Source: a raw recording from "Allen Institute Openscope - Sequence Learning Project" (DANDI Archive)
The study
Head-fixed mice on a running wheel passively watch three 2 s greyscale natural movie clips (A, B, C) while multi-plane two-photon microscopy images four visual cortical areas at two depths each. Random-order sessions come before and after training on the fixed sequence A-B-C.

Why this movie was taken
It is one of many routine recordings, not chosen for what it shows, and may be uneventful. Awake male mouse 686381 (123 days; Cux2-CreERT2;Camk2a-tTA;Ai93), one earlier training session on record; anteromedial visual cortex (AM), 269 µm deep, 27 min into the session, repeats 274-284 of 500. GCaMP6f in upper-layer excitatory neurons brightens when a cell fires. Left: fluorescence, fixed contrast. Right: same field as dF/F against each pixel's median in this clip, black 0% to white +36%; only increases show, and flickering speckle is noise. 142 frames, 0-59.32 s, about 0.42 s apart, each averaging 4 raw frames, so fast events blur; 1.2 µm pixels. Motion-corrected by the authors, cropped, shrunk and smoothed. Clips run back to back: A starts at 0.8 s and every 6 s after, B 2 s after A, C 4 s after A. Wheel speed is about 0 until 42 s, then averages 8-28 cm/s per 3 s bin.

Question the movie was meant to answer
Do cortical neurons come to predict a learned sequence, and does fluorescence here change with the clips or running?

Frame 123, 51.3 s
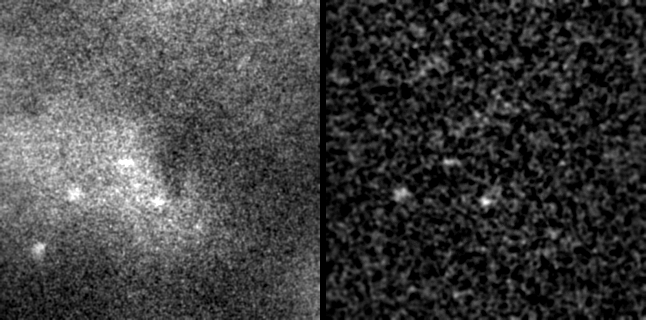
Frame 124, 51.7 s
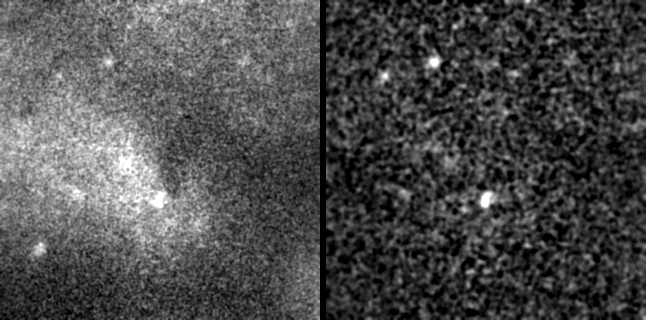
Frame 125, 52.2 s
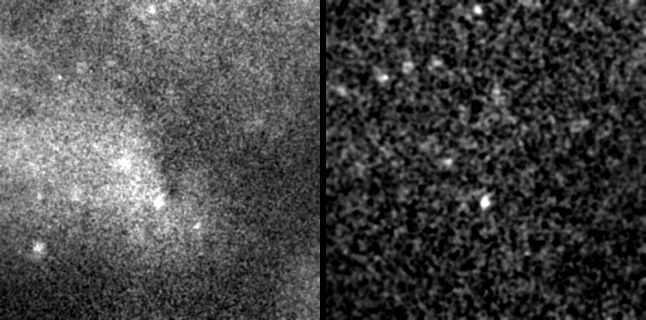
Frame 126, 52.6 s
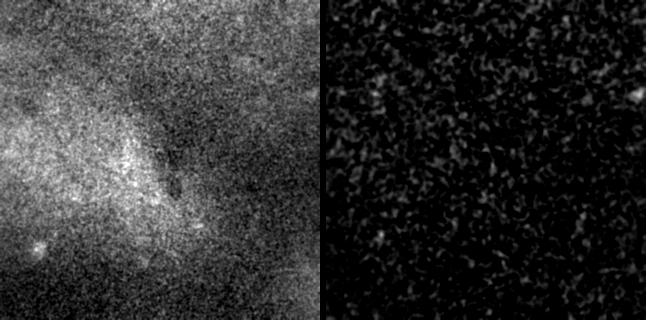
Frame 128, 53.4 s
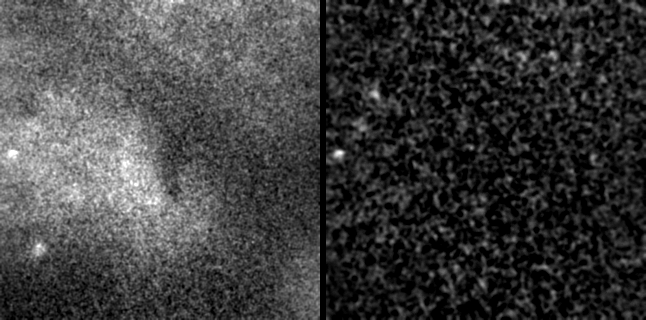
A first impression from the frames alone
A one-off population and neuropil event in clip B, ending almost together. Seen: the vessel-tip neuron is up at 51.3 s and saturates the display at 51.7-52.2 s while three or more cells above the glow brighten in turn. The diffuse signal peaks at 51.7 s. By 52.6 s nearly all of these are close to background. The notes measure the extra diffuse rise as nearly three times larger over the brightest tissue than over the dimmest, which an even layer of screen light cannot produce. The next B lacks the event. Inference: a brief arousal state, shared input or a strong scene response may have passed over the plane. A small axial movement is a less likely alternative but is not excluded.

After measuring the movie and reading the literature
One brief brightening of spots and surrounding tissue
Once in a one-minute recording, while a mouse was in a running bout and watching a familiar film clip, six small spots and the whole labelled background of a visual brain area brightened together for about a second; the cause was not tested, and a passing change of arousal or movement is the likeliest of several readings.

What limits this finding comes first. Its cause cannot be tested here: pupil, fine speed, body video, companion planes and a z-stack are missing. The vessel shadow brightens in the same proportion as its surroundings, which was the first reader's own refuter, although scattered light can do this. The number of active spots, six onsets, is within the range of other running windows, up to eight.

What is seen is one event. The tissue is a hazy patch of anteromedial visual cortex, nearly silent while the mouse sits still for 42 s. When it runs, sparse spots flash. At 51.7-52.2 s six of the 34 spots found in the clip peak together, by 30-75% above local baseline. The background brightens at the same time, in two parts. One is a regular additive wave of the same size in dim and bright tissue at this phase of every cycle, as leaking screen light would give. The other is proportional to baseline, about 8% over the field, in 16 of 16 tiles and beyond 40 pixels from any active spot. Its gain passes 0.10 in 2 of 142 frames, both here. It does not end with the spots: about half remains until 53.4 s, and the sharp end on screen is mostly the regular wave falling.

It is not simply the picture: 1 of 3 running B clips has it. Nor is it simply running: speed is falling at 51 s, only 1 of 9 upward speed steps in other movies has a comparable rise, and in 4 of 5 other movies gain does not follow running. Within this clip gain and spot counts do follow the running bout without the event frames (r=0.66 and 0.74), but that is one bout. One of five other movies has a comparable, less even event.

A passing arousal or movement surge is the likeliest reading, at about 45%. A whole-field optical change (20%), a state-dependent response to B (20%) and chance overlap (12%) remain. Sideways movement is excluded to about half a pixel; simulated defocus goes the wrong way, but a shift to a brighter plane or a laser change is not excluded. Processing cannot produce it, though frame averaging hides its order, and one minute of a session cannot show that it is rare.

Such events are known: in the same mouse line, fidgets evoke global events across the field with little image movement (PMC9512619), and neuropil fluctuates coherently over 200 µm (PMC5519560). The record does not mention this one. What is left is a single unaligned case in AM.

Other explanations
1. Whole-field optical change (laser power, small axial shift, blood volume) for the diffuse part: about 20%. For: the rise is nearly proportional everywhere, including vessel shadow (10.5-11.3% against 8-10% in its ring), and static fine structure is 11% stronger (rest SD 3%). Against: six discrete spots rise 30-75% at the same time; simulated defocus of 1-3 px lowers fine-structure gain to 0.97-0.78, opposite to what is seen; frame-to-median correlation unchanged (0.578, 0.591 against 0.589). A shift into a brighter or sharper plane is not excluded, and no negative peaks were found but that check was never calibrated on a real axial shift.
2. Response to clip B that depends on running, gaze or trial: about 20%. For: clip-locked responses limited to running do exist here, e.g. (44,148) in 3 of 3 running As and 0 of 7 earlier ones; (288,111) also in 3 of 3. Against: only 1 of 3 running Bs has the event.
3. Chance overlap of a diffuse fluctuation with ordinary sparse running activity: about 12%. For: spot number is within the running range. Against: the two gain frames are the largest of 142 and coincide with the largest frame count (5), but this is one event.
4. Additive screen light alone for the extra: about 2%. It explains the regular wave only.
5. Blur from active cells: about 1%; the rise is unchanged beyond 40 px.

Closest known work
Nearest: PMC9512619 (passages read). Same institute and genotype (Cux2-CreERT2;Camk2a-tTA;Ai93), passive viewing; spontaneous fidgets 'evoked clear global events across large portions of the field of view with minimal movements of the 2p image', with phasic cells. Same: brief field-wide event, a few phasic cells, no image shift. Different: aligned to behaviour video, areas VISp, VISpm, VISal, VISl. Left as new: only one unaligned instance in AM, with the additive clip-locked light separated from the proportional rise.
PMC5519560 (passages read): stimulus-independent neuropil fluctuations coherent to at least 200 µm while cells are weakly correlated. Different: V1, gratings, OGB and GCaMP6s, anaesthesia or quiet wakefulness.
PMC8967903 (passages read): Allen data including AM; running tunes many cells, net correlation negative in anterior extrastriate cortex, which goes against a simple running increase here; reliability rises. No neuropil events.
PMC8397750 (passages read): V1 movie responses are sparse episodes with trial-to-trial and weekly variation; no diffuse event.
PMC5105162, PMC5883328, PMC5030095 (abstracts in search results only, not opened): arousal or running alters cortical state.

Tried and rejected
Phase correlation failed on an unsupported option; replaced by a calibrated least-squares shift. The stable spot at (39,248) as a laser-power reference gave 69,888 and 73,193 against 60,576 running and 66,917 at rest (SD 5,300-6,700): slightly high, too noisy to decide, and it does not exclude a laser change. Excess synchrony of spots: not significant. Spot recurrence as evidence of uniqueness: weak after the selection control. Run onset as trigger: rejected, 1 of 9 steps. An untemplated ratio map misled in dim tissue; replaced by templated tiles. 
PROCESSING. The right panel's fixed per-pixel median and scale cannot create the event, which I measured in the left panel. Averaging 4 raw frames blurs order and may mix jitter within 0.42 s; a one-raw-frame flash would be diluted, not spread over two frames. The authors' motion correction is lateral only as far as I can test. The gamma and contrast were inverted; 0.5% of pixels clip at black and 0.03% at white, too few for an 8% field-wide rise. Excerpting one minute of about 67 makes 'one-off' a statement about this clip only.

